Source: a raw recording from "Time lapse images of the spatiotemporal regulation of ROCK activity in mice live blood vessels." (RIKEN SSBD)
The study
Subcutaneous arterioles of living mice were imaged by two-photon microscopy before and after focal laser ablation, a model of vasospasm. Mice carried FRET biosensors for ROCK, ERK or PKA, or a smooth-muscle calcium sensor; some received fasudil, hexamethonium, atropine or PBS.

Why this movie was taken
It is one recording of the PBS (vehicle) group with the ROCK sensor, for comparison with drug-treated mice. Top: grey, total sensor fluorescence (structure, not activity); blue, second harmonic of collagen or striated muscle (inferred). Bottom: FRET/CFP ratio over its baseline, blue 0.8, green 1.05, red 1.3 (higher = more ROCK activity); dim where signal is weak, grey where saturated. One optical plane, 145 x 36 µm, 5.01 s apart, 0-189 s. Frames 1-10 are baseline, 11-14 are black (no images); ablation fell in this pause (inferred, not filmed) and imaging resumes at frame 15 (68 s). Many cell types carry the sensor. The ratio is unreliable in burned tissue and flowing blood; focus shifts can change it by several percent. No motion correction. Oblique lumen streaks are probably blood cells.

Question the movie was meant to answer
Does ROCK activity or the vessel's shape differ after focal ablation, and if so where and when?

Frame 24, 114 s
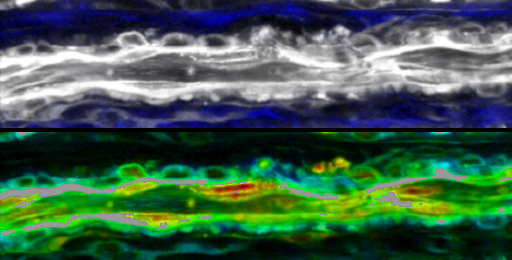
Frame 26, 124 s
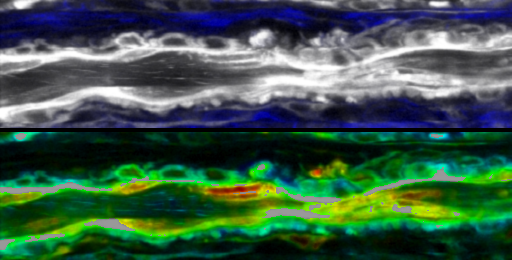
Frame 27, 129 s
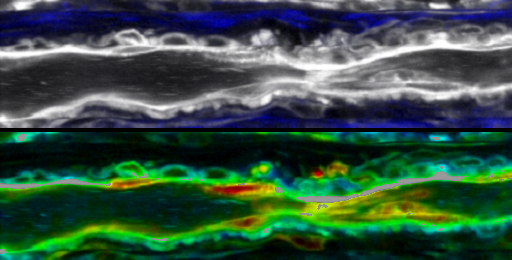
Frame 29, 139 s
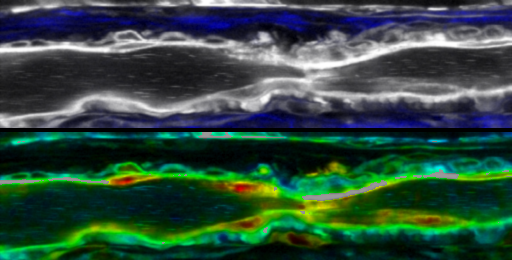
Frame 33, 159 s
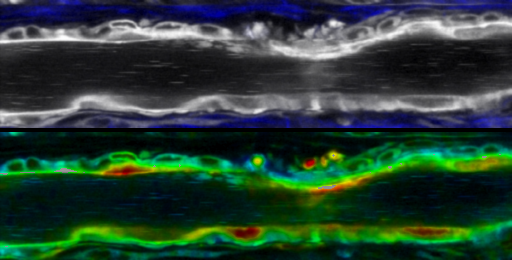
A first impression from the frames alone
The late endothelial ratio rise is concentrated in probable nuclear regions, not along the whole lining. Seen: from about 129 s, when much of the lining leaves saturation, the thin stretches between lenses read near baseline while the lenses become strongly raised. The lining of the burned bulge is the main exception. Inference: if this is kinase activity, it is centred on the nucleus or perinuclear cytoplasm, not the cortex where ROCK-driven tension is expected. A stress kinase acting on the sensor in the nucleus, or a ratio bias in sensor-dim compartments, would look the same. The notes treat the nuclear offset as a confound and do not ask whether the response itself is compartment-specific.

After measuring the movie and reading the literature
Vessel-lining signal rises between nuclei too
After a laser burn the sensor reading looks hottest in three probable nuclei of the vessel lining, but these already read higher before the burn, and the thin lining nearest the burn rose as much as one of the three, so a nucleus-centred response is not shown.

The tests that would settle this question cannot be run on these files: raw channels, a nuclear marker and a phosphorylation-dead sensor are missing. What can be tested is whether the thin vessel lining really stays near baseline while lens-shaped, probably nuclear, regions rise.

The lenses are real. Three of three end with the highest readings, gaining about 16, 15 and 10% in fixed regions (similar with tracked regions). All three already read higher than nearby lining before the burn, visible as warm patches in frames 8 and 10.

The thin lining does not stay at baseline. On the lower wall, where little is saturated, five of five non-lens stretches rise. The stretch between the two lenses gains 12%, as much as lens B; the shoulder and left stretches gain 6-7%; the field ends gain 2-3%. Comparing only equally bright pixels gives 10% for both lower lenses and 14% between them. The rise is therefore graded around the injury and not confined to lenses.

The simplest account is one lining-wide rise added to a pre-existing lens offset. Thin lining is partly blended with muscle, which reads lower and rises less. A simulation with one uniform endothelial rise gives weaker apparent gains in thin lining (7.5-11.6%) than in lenses (13-14%), but its parameters were assumed. Display smoothing, saturation masking and the fixed colour scale strengthen the impression.

Evidence against this account must be stated. Lens 1 and lens A, two of three, exceed all their comparison stretches, and lens 1 gains far more than largely unsaturated upper lining at a roughly similar distance on the other side (4.5%). These two lenses also keep climbing while the lining between lenses is flat. In recording 191220_6c, four of four perivascular nuclear interiors rose relative to their rims, by 0.01-0.05.

Other movies do not establish a lens-selective endothelial rise. In 200616_08 one lens gains 10% against 7% beside it, and a remote lens does not change. In 191220_6c two lenses change by +2.5 and -1%. Lens-free lining rises in two further movies. One movie was too blurred to measure.

Seen: lining between lenses rises, and lenses start high. Untested: whether the lenses are nuclei, whether blur explains the remainder, and whether the ratio reports ROCK. An earlier ROCK FRET sensor is said to cross-react with PKA, though not shown to be this one. The probable source paper (Imanishi et al. 2021, cited) could not be opened; no equivalent result was found in the papers searched.

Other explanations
1. Nuclear or perinuclear response genuinely larger than cytosolic (about 17%). For: 2 of 3 lenses here; 4 of 4 perivascular nuclei in 191220_6c. Against: lens B equals the lining beside it; 0 of 2 lower lenses in 191220_6c show a clear rise; the 200616_08 lens is only slightly above its neighbour.
2. Cell-to-cell heterogeneity: the cells of lens 1 and lens A respond more as a whole, and only their thick part is resolved (about 10%). For: lens B and A differ; red extends beyond the dim lens. Cell borders are not visible, so untestable here.
3. Ratio bias in dim compartments as the main cause (about 5%). For: within the lining dimmer pixels read higher even at baseline. Against: dim tissue outside the lining shifts mostly by 1-2% (up to about 5% in one lower-wall brightness bin), and the between-lens lining rises at matched brightness.
4. Focus change or muscle moving through the plane (about 3% as main cause): may add several percent anywhere.
Separate issue: which kinase is read. A later paper says an earlier ROCK FRET sensor cross-reacted with PKA (PMC11548655); not established that it is this sensor.

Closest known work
Nearest opened: PMC11548655 (passages), a single-colour ROCK sensor in fibroblasts. Same: asks where in the cell ROCK is active. Differs: reports high activity at protruding and retracting areas of cultured cells; no injured endothelium. Left as new: at most an unproven excess in 2 of 3 endothelial lenses.
PMC13578819 (opened, passages): ROCK, PKA and ERK FRET imaging by two-photon in mouse vas deferens. Same: ROCK ratio rises with contraction. Differs: smooth muscle; no compartments in the passages read.
PMC7383902 (opened, passages): review of intravital FRET imaging; nothing on nuclear endothelial ROCK in the passages read.
PMC6226480 (abstract only): ROCK2 at gene promoters with STAT3 in T cells, so nuclear ROCK2 is conceivable; different cell and time scale.
Imanishi et al. 2021: citation only, not opened.

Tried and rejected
- Automatic x-registration: several frames misregistered, so replaced by tracked lens peaks and then by fixed columns and rows to remove selection bias. The fixed columns shift by stepped drift for the upper wall and lens A.
- General dim-pixel bias as main cause: mostly 1-2%, up to about 5% in one lower-wall bin, too small for the lenses.
- Upper thin lining as evidence of no rise: too few usable pixels (13-62%).
- First maps of 191220_6c and 200616_05 failed, repeated; saturation and movement still limit them.
- Perivascular nuclei in 191220_6c: fixed windows, ring brightness changed between periods, so suggestive only.
- Could processing produce the pattern? Yes in part: display smoothing, saturation masking, clipping at 1.3 and one optical plane all favour wide dim lenses over thin bright lining.

